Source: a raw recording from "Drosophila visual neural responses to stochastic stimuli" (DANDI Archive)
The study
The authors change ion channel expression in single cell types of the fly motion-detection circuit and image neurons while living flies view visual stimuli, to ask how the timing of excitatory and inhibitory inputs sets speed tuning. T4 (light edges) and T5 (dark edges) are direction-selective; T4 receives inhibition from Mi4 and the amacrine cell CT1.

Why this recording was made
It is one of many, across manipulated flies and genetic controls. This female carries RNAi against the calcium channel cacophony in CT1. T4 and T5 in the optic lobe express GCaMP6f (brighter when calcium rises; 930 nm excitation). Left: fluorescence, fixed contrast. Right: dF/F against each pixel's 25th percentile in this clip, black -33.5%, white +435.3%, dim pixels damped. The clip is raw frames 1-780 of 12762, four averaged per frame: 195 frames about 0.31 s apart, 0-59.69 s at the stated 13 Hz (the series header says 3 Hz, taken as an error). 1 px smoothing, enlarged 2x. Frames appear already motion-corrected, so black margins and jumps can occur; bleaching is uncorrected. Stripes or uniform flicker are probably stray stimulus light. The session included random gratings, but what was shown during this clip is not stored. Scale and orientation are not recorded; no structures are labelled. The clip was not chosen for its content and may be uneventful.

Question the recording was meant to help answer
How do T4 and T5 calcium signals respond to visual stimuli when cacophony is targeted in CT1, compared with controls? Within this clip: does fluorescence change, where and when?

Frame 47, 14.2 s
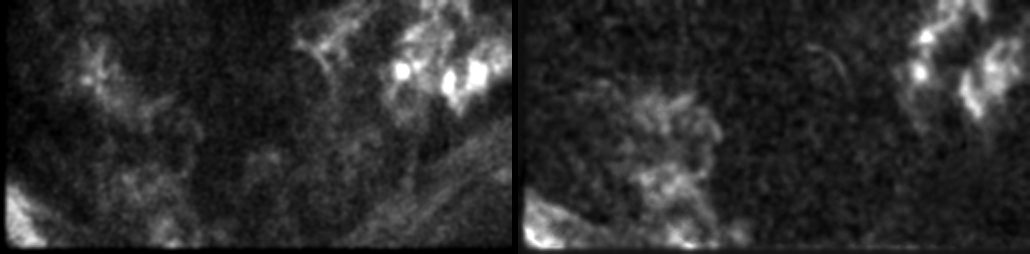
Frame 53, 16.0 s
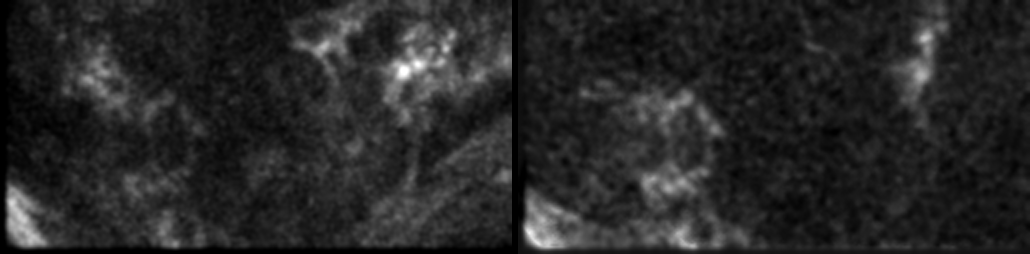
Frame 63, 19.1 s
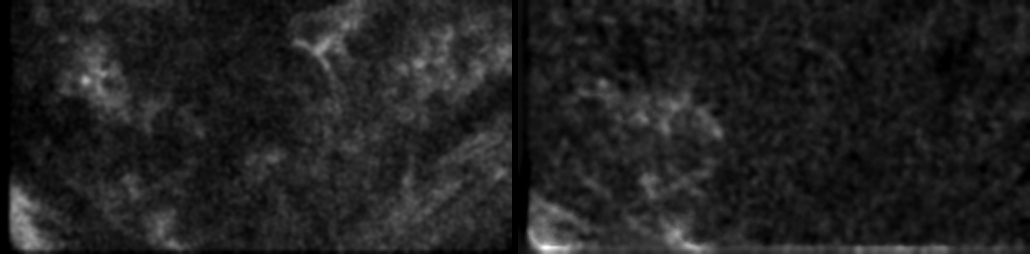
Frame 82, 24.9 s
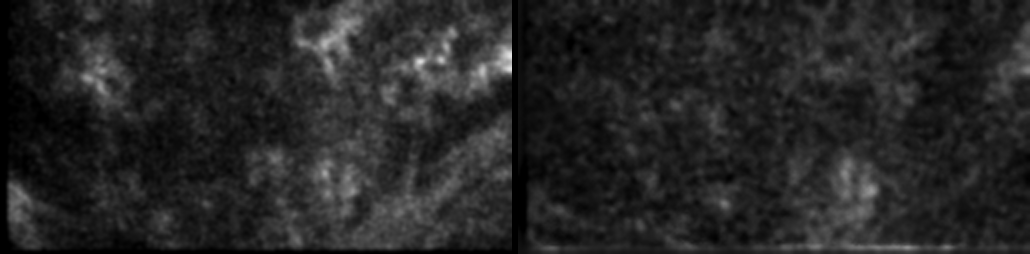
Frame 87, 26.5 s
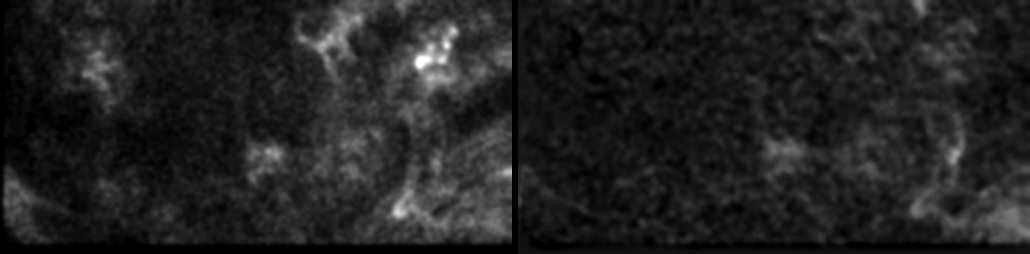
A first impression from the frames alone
The strongest responders do not keep the interval followed by the other tissue. Frames: the puncta cluster surges at 14.2 and 32.9 s, only 61 frames apart. The first surge comes about 15 frames after the trio's 9.5 s appearance; the second comes about 3 frames before its 33.8 s appearance. No puncta surge occurs one 79-frame interval after 14.2 s (about 38.5 s), nor before the 58 s onset. Inference: if part of the stimulus repeats, these cells either follow an element whose timing or direction varies from cycle to cycle, or are gated by the fly's state or eye position. Loss of timed CT1 inhibition could also make responses less regular, but nothing here isolates that.

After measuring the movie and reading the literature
Fly motion cells light up in reversed order
A cluster of fly motion-detecting fibres that seemed to fire at irregular times probably follows the stimulus: in this fly and four others activity crosses the tissue one way and, about 20 seconds later, the opposite way, so this cluster comes last the first time and first the second time.

T4 and T5 terminals form a map of visual space, so an edge moving across the eye should light them in sequence, and an edge moving back should light them in the opposite sequence. That ordinary geometry probably accounts for the first reader's puzzle. Two limits come first. The stimulus was not stored, so the cause is inferred; and in this movie alone the spatial test is not decisive (36% of 42 shifted maps do as well), because its active tiles fall into a left and a right group.

The observation is sound. The puncta jump between frames 46 and 47, peak at 48, jump again between 107 and 108 and peak at 109. The process beneath brightens too. Nothing comparable occurs near 38.5 s or before 58 s. A weaker rise at 87-91 was missed.

The interpretation compared the cluster with one place on the opposite side of the field. Timing every responding tile shows activity running left to right in frames 36-53 (rho 0.69 with x) and right to left in 105-121 (rho -0.90). Intervals differ between places, from 58 to 78 frames, while the sum of the two peak times lies within 2 frames of its median in 103 of 122 tiles. The puncta and right patch obey the sum set by the remaining tissue in 40 of 42 tiles. The fixed-sum rule predicts 108, regressions 110.5-111.3; 109 is observed. Three of 16 other late tiles disobey.

The evidence that carries the case is replication. Event times correlate with this movie in 5 of 5 other flies (r 0.49-0.69). The reversed order holds in 4 of 4 testable ones: two CT1 cac RNAi flies and both genetic controls (rho -0.79 to -0.89), beating the shift null in each, though on only 14 shifts in one. A region in the transgene control peaks at 48 and 108. Irregular timing caused by CT1 loss is therefore not needed; eye position or state remains possible for this fly but unlikely. The trio's 79-frame spacing recurs in 3 of 5 others.

Against full regularity, the weaker sweeps near 80 and 155 lack a clear order in this movie. Frame averaging limits timing to 0.31 s and cannot reverse an order; realignment leaves it intact.

The nearest opened study began T4/T5 recordings with light and dark edges moving in four directions, so a similar opening here is plausible. The source paper could not be opened. The finding is real in the pixels but ordinary in its likely cause, with no evidence of a CT1 effect.

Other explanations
(1) Fly state or eye position gates the cluster. For: not tracked; main-movie map alone does not beat the spatial null. Against: timing is near that predicted from the remaining tissue, the event clock is shared by 5 of 5 other movies, and control 210 has a region peaking at 48 and 108. About 5%. (2) Less regular timing after loss of CT1 inhibition. For: the main movie has the largest tile-sum SD (2.18; controls 0.77, 1.58). Against: the other two RNAi flies are 0.95 and 1.57, and both controls show the reversed order. Only 3 RNAi and 2 control flies. About 3%. (3) A cycle-to-cycle change of element timing or direction, the first reader's first alternative: partly right, as direction appears to reverse, but on a schedule shared by flies; counted within the best explanation. (4) Motion, focus or display artefact: shifts at most 2.4 px, realigned main data give rho -0.79; about 1%. (5) Intrinsic travelling wave: would not share a clock across flies; about 1%. Other/unknown about 2%.

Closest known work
Nearest opened: PMC13211874 (passages): T4/T5 recordings always began with ON and OFF edges moving in four directions, for selecting regions of interest. Same: cells, calcium imaging, probable kind of opening stimulus. Differs: C2/C3 manipulation; reversed order across the field is not discussed in the passages read. PMC5582866 (opened, passages): optic-lobe neuropils columnar and retinotopic, T4/T5 selectivity measured with moving gratings and ON/OFF edges; no latency map in passages read. PMC5047565 (opened, passages): lobula plate axons may follow a retinotopic organisation; no sweep-latency analysis in passages read. PMC9474608: could not be opened. Left as new: nothing of biological substance, only the description of this clip.

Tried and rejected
Went against the reading: torus-shift null not beaten in the main movie (0.357); column-roll test modest (-0.83 vs lowest rolled -0.72); 19 of 122 main tiles are more than 2 frames off the median sum; 3 of 16 other late tiles in sweep A peak at 116-117 in sweep B, not early; regressions predict 110.5-111.3 rather than 109; weaker sweeps near 80 and 155 show no clear order relation in the main movie (A/C 0.11, B/D -0.39), though A/C is 0.84-0.94 and B/D 0.59-0.92 in the four other flies; C/D, which should be negative, is only -0.21 and -0.23 where testable (058, 210); puncta-like profile absent in 3 of 5 movies. Shift estimates of up to 184 px at 8 frames of movie 355 (40-43, 113-116) are either failed registration or the record's re-aligned jumps; dropping them leaves 79 tiles with rho -0.83. Processing: the 4-frame average limits timing to 0.31 s and cannot reverse order; raw versus realigned, doubled threshold and wider windows leave rho at -0.71 to -0.90 in all five flies; gamma and 8-bit display are monotone apart from saturation. Analysis windows were chosen after seeing the traces. The one-minute excerpt could make a longer regular sequence look irregular. NMF mixed drift with signal and was used for timing lists only.

